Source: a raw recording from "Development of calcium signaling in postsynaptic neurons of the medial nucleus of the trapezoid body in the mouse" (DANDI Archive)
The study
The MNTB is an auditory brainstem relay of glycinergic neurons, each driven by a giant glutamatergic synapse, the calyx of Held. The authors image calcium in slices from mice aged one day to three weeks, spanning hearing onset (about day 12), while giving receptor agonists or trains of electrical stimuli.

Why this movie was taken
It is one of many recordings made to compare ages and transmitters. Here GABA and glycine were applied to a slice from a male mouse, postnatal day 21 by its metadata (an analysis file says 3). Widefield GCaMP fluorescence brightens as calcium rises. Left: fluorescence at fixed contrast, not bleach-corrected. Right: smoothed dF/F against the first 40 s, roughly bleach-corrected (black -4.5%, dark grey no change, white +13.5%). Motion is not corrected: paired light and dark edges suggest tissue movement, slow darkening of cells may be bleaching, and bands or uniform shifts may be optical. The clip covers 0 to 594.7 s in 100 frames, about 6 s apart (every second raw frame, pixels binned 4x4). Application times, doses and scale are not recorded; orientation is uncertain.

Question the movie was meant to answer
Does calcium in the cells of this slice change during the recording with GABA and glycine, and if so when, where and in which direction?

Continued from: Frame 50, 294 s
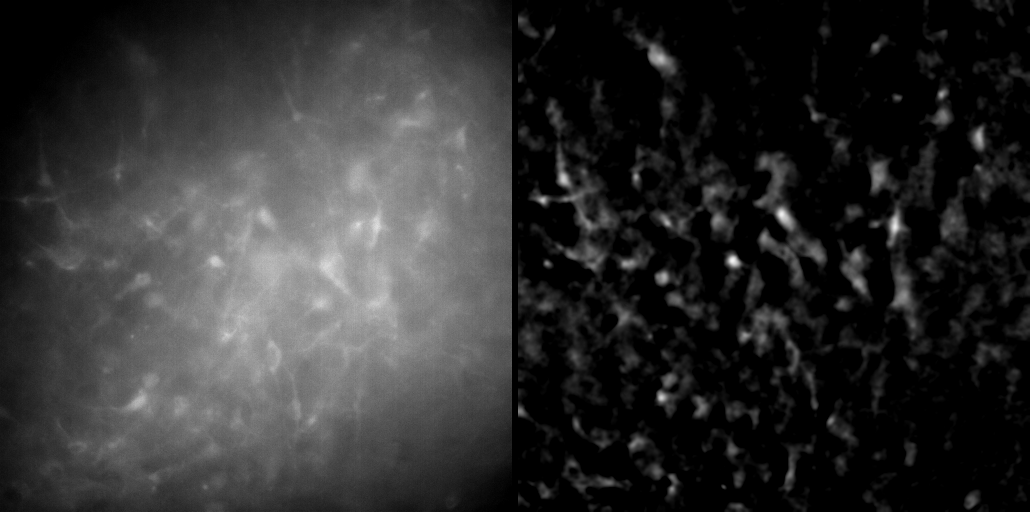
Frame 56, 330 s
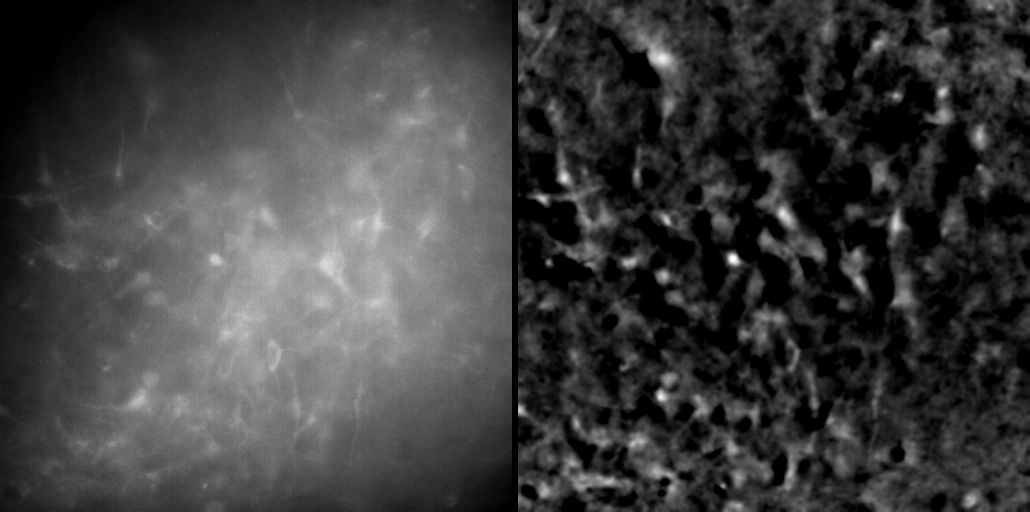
The neurons again show no calcium change of their own. The edge dimming holds to 306 s apart from a slight lift, then reverses in one step of about 3% at 312 s and stays reversed through 330 s. Somata, processes and cell-poor tissue brighten together along the same two edges, while the central group does not change at that step. GABA or glycine washing out should release neurons more gradually and individually, so an illumination change fits better. The step only returns the edges to about their level of 288 s. It does not undo the slow decline that began near 216 s, which has instead flattened out, with a small shared lift of about half a percent or less from 312 to 330 s.

The central soma-sized deficits reappear as discrete dark patches where the surrounding tissue recovers. Sustained low calcium in those cells is possible, but displacement and bleaching remain simpler. Depth is still drifting: two descending processes and an outlying tapered cell sharpen while a bright central soma softens and its dF/F slips, so that fading is probably defocus rather than inhibition. The small round soma stays bright without decaying.

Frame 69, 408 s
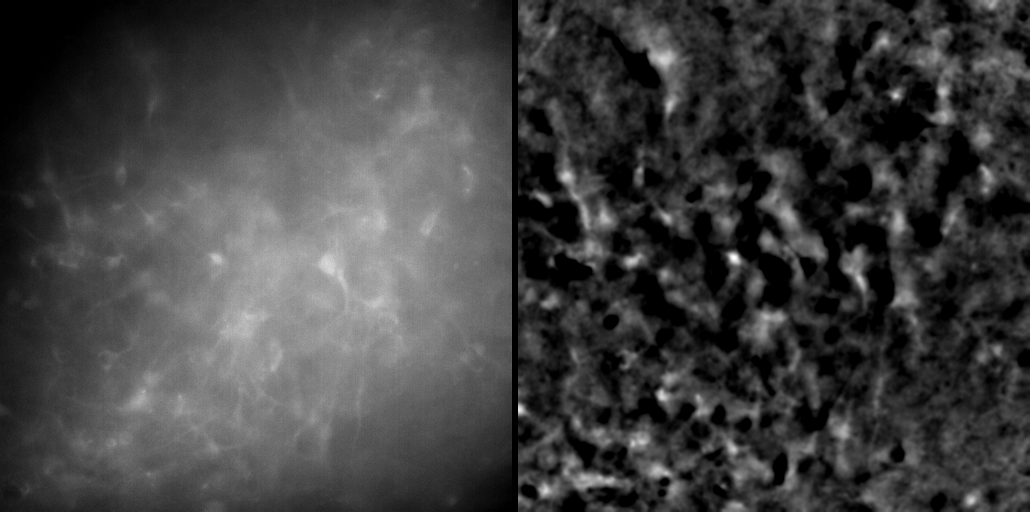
The neurons show no convincing calcium response over these 78 s; the slice dims slowly, flickers once and shifts depth. Somata, processes and cell-poor tissue lose about 1.5% together from 354 to 384 s, margins and centre alike. This is slow enough for GABA or glycine arriving through the bath, but the shared loss and its partial lift by 408 s fit focus or lamp drift at least as well. At 390 s the two opposite edges alone drop a further 4% and regain it by 396 s, another illumination step.

Depth changes mostly gradually, with small steps near 366 and 402 s. A central soma that was already bright at 330 s keeps its body while its process slims and curves, and two somata nearer the margin gain crisp edges. Meanwhile the ring-like soma, several upright processes and the small round soma soften. Calcium entry could brighten a soma and its process, but would not blur neighbours at the same time. The small round soma's brightness slips most at the 402 s step, which strengthens the view that its lasting brightness came from focus rather than calcium loading. Many central deficits persist, so sustained inhibition remains untested.

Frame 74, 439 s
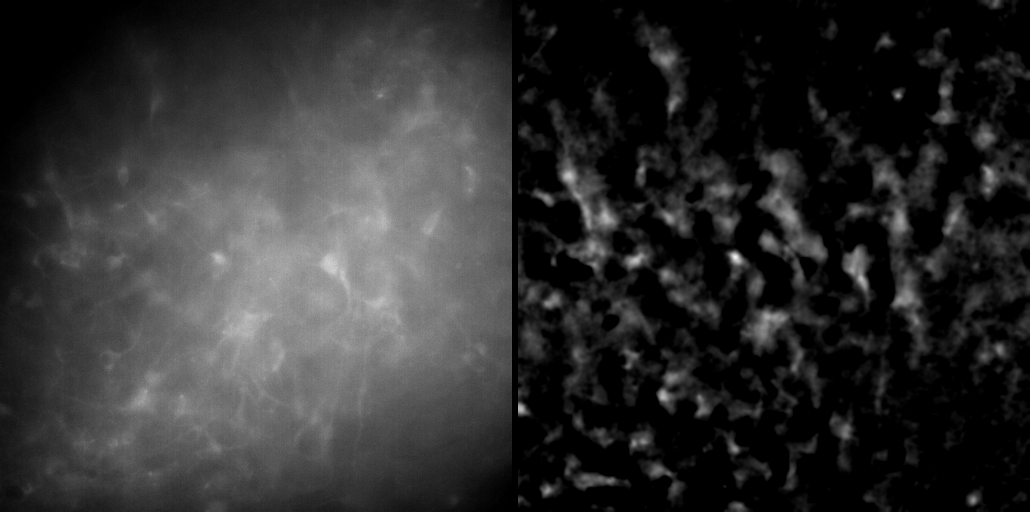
The neurons show no separable calcium change in these 31 s. The central soma with the curving process stays bright and sharply outlined through 439 s, with none of the decay over seconds expected after a burst of spikes. It was already bright well before 408 s, so it is probably a strongly fluorescent cell held in focus rather than a responding one, although steadily raised calcium cannot be excluded.

The light on the tissue wavers. At 420 s the two opposite edges dip by about 2% while the central group holds, and they recover by 427 s. At 433 s somata, neuropil and cell-poor tissue lose about 1% everywhere, and by 439 s the edges alone drop by a further 3.5%. Inhibition by GABA or glycine should not follow that edge geometry, so illumination steps are likelier; the small loss at 433 s is shared by cells and cell-poor tissue and is no more specific. Cell outlines hold as the tissue slides slightly sideways, so focus seems steady. The older central deficits neither lift nor reveal newly inhibited neurons, and near the edges a small calcium fall could be hidden.

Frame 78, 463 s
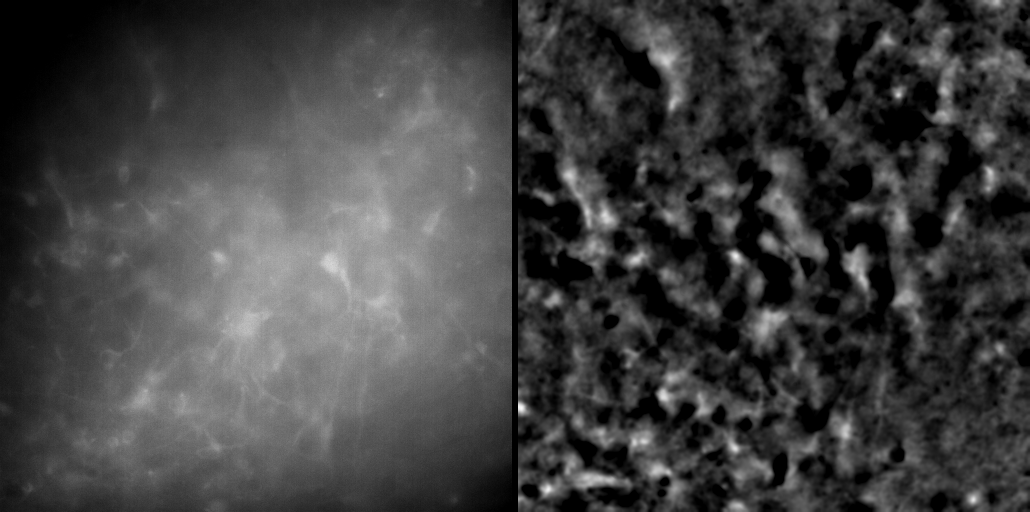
The neurons show no calcium change of their own in these 24 s; instead the edge darkening of 439 s lifts by 445 s, returns at 457 s and lifts again by 463 s. Near the two opposite edges, somata, processes and cell-poor tissue switch together by 3-4%. The central group does not switch with them: at 457 s it brightens by nearly 1% just as the edges darken, and it keeps that gain at 463 s. Bath-applied GABA or glycine could hardly reach and leave the edges this quickly, or act in opposite directions across straight borders, so the illumination reading grows stronger. The faint descending process near the crowded group shows it well: its far end fades and returns in step with the neuropil beside it.

The central soma with the curving process stays bright and sharp, again without the decay of a spike-driven transient. The small central lift is shared by neuropil, yet many soma-sized deficits remain at the display floor with sharp borders. Old displacement or bleaching still explains them most simply; a small recovery or deepening of calcium below that floor would be invisible.

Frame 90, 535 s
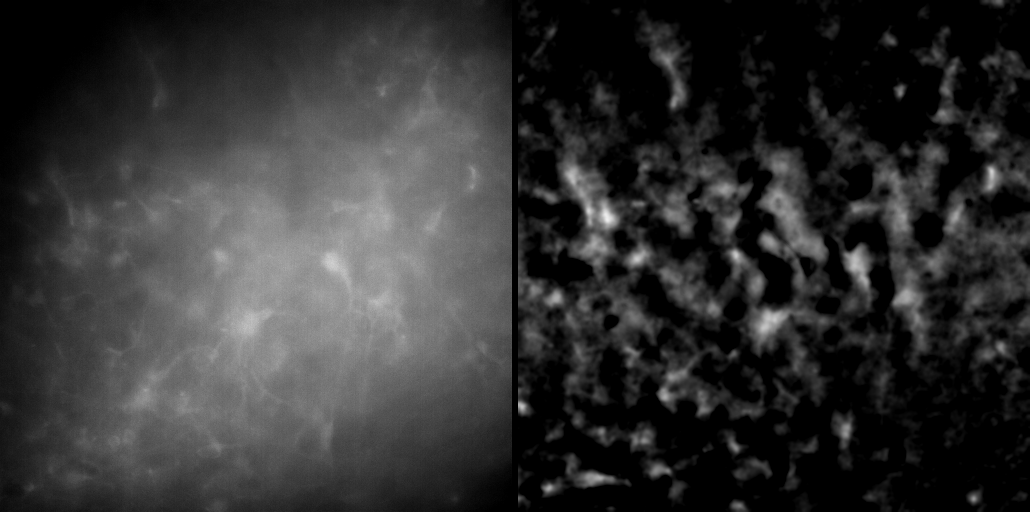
The neurons show no calcium change of their own in these 72 s, during which the tissue moves without any jolt. The central soma with the curving process, its bright-flanked neighbours and the soma-sized deficits keep nearly the same shape and contrast. Depth still creeps, as the small round soma softens and fades, so the test is good but not at fixed focus. No soma flares and decays as GCaMP would after a spike burst, and no deficit lifts as it might on release from inhibition.

The two opposite edges darken abruptly at 505 s, by 4-5% against almost nothing in the central group, stay dark at 511 s, recover by 523 s, and darken again at 535 s. Somata, processes and cell-poor tissue there fall together, so the illumination reading holds.

If GABA or glycine is present now, it is not visibly depolarising these cells enough to admit calcium. That would suit mature, low-chloride neurons, but absent transmitter or unresponsive cells would look the same. MNTB neurons in slices often fire little spontaneously, so inhibition could also leave calcium almost unchanged.

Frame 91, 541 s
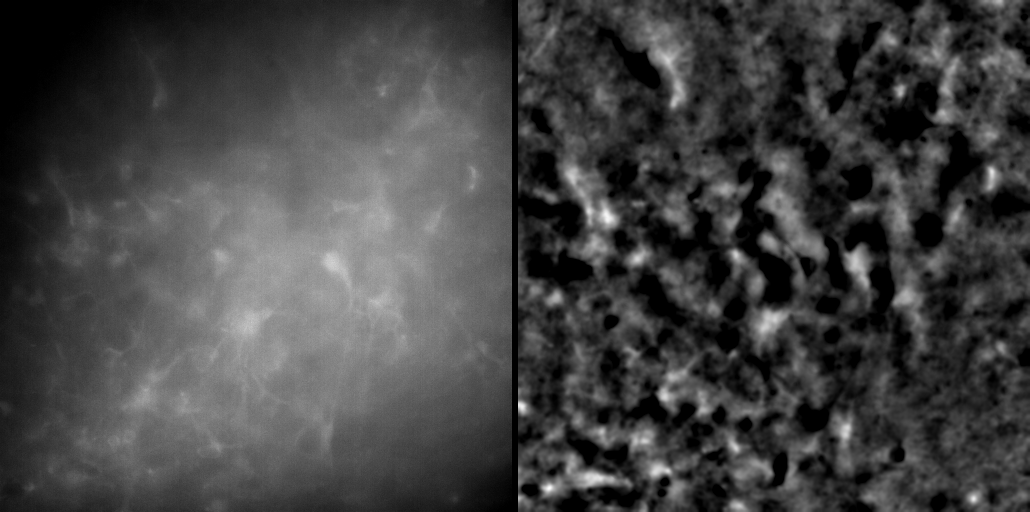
The neurons show no calcium change of their own in these 6 s; the darkening of 535 s simply lifts. Tissue brightens most toward the same two opposite edges and little through the middle. The cell-poor region near one margin returns close to baseline as fully as the cell-rich tissue, although it has few visible somata to release from GABA or glycine. Illumination again explains this better than washout.

With the neuropil restored, the outlying cells can be judged again. The tapered neuron still has an elongated dark flank beside its bright process, and rounded, soma-sized deficits stand out near the opposite margin. Such deficits in dim outlying tissue are not explained by stronger bleaching of the bright centre alone; cells displaced or moved out of focus since baseline fit better, though lasting inhibition of single neurons cannot be excluded. The central soma with the curving process and its dark flanks are unchanged, so focus held.

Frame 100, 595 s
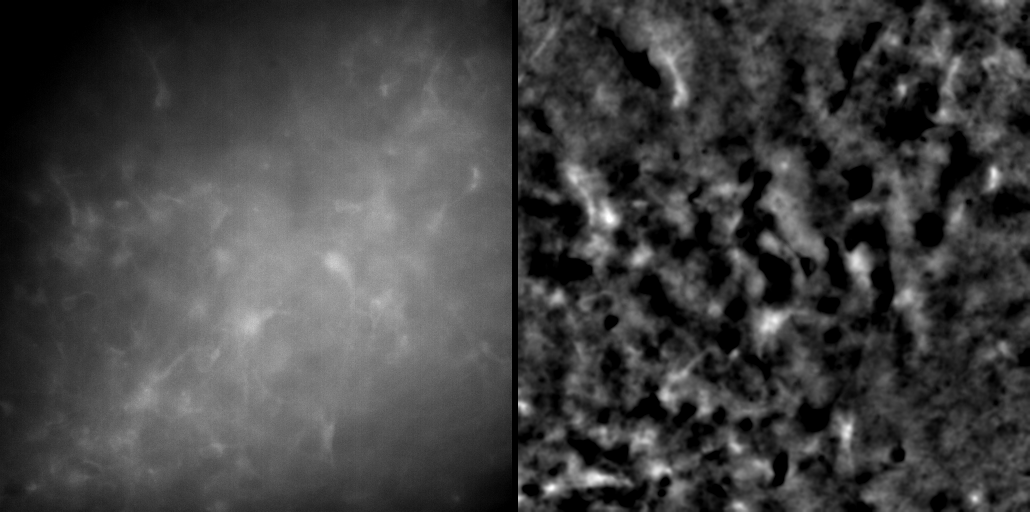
The neurons end the recording without a calcium change that can be attributed to GABA or glycine. Fluorescence is nearly steady to 553 s, rises by about 1% at 559 s, stays up through 577 s and eases by about 1.5% by 595 s. Unlike the edge flickers, this affects margins and centre equally, but cells, neuropil and cell-poor tissue still share it, so lamp or focus change fits better than activity in neurons. The tissue also jolts slightly sideways and back around 577 s. The soma with the curving process softens slightly, while a nearby central soma's side process and the outlying tapered soma become clearer. A small bright cell near the margin also sharpens and stays bright, so focus shift explains it more simply than calcium entry.

Many soma-sized deficits persist to the end, so the test of reversal at stable focus was never met. Over the whole movie, the only candidate local calcium rises are those of two marginal cells at 42-54 s and one small spot at 162 s, none linked to a known application. Absence of widespread excitation would suit mature, low-chloride neurons, but with application times and age uncertain it cannot establish that, and inhibition of quiet cells could leave calcium nearly unchanged.

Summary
MNTB principal neurons are normally fired by the calyx of Held, and their spikes admit calcium that GCaMP reports. GABA and glycine open chloride channels, so low internal chloride should quiet a neuron, whereas high internal chloride in immature cells can depolarise it enough to admit calcium. Here the neurons showed no widespread or sustained calcium rise attributable to either transmitter. Two marginal cells brightened by about 4% at 42-54 s, and one small spot by about 6% at 162 s. Two kinds of shared dimming crossed the slice. Fast steps of 2-5% hit cells and cell-poor tissue along two opposite edges while the central group held or even brightened (for example 114-126, 294-312, 439-463 and 505-523 s); similar bands appear in other recordings of this study, so they are almost certainly optical. Slower falls, of about 3.5% at 36-78 s (half regained by 102 s), 3% at 204-264 s and 1.5% at 354-384 s, involved margins and centre, cells and cell-poor tissue equally and remain ambiguous. The slice also drifted sideways and in depth, so different cells are in focus at 0, 114, 270, 408 and 595 s. Dark patches where baseline somata lay persisted to the end, most simply from displacement, defocus and bleaching.

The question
The movie answers only partly. It argues against strong, synchronous calcium entry in the visible neurons at the sampled times: no group of somata flares and decays. Such a response can be seen with this method, because in a recording filed under the same animal, with AMPA, whole somata brightened one after another from about 168 s and many stayed bright for a minute or more. The only candidate rises here, at 42-54 s and 162 s, cannot be tied to an application. The movie does not establish a decrease: dark somata at 114, 270, 408 and 595 s never recovered at stable focus, and shared dimming could hide small falls. With application times unknown and age disputed, absence of excitation cannot show that the transmitters were inhibitory, or even present when cells were in focus.

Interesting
First, a tapered marginal cell brightened throughout its body at 42 s and was back to its earlier level by 54 s, while a second marginal soma brightened at 48-54 s. Both are visible before and after, so calcium transients are likelier than debris; whether the cells spiked spontaneously or responded to early transmitter is open. Confidence is moderate that calcium rose and low on the cause; faster imaging with timed applications, a glutamate-receptor block and tetrodotoxin would help.

Second, the focal plane passed through different cells, mostly gradually, with small steps such as those near 54, 366 and 402 s. The movement is fairly certain, its cause is not. Chloride and water entry could swell tissue, but bath flow or stage drift is likelier. Vehicle applications, z-stacks and a calcium-insensitive marker would separate these.

Third, the cells look diverse: filled bright somata at 0 s, ring-like somata at 114 s, branched cells with long processes at 270 s. Rings probably reflect a nucleus free of GCaMP, filled somata possibly nuclear indicator in stressed cells, and branched cells perhaps other neurons or glia. The AMPA recording shows closely packed rounded somata, as expected of the MNTB, whereas few cells here have that form, so how many are principal neurons is uncertain. Confocal imaging with nuclear, viability and cell-type markers could test this.

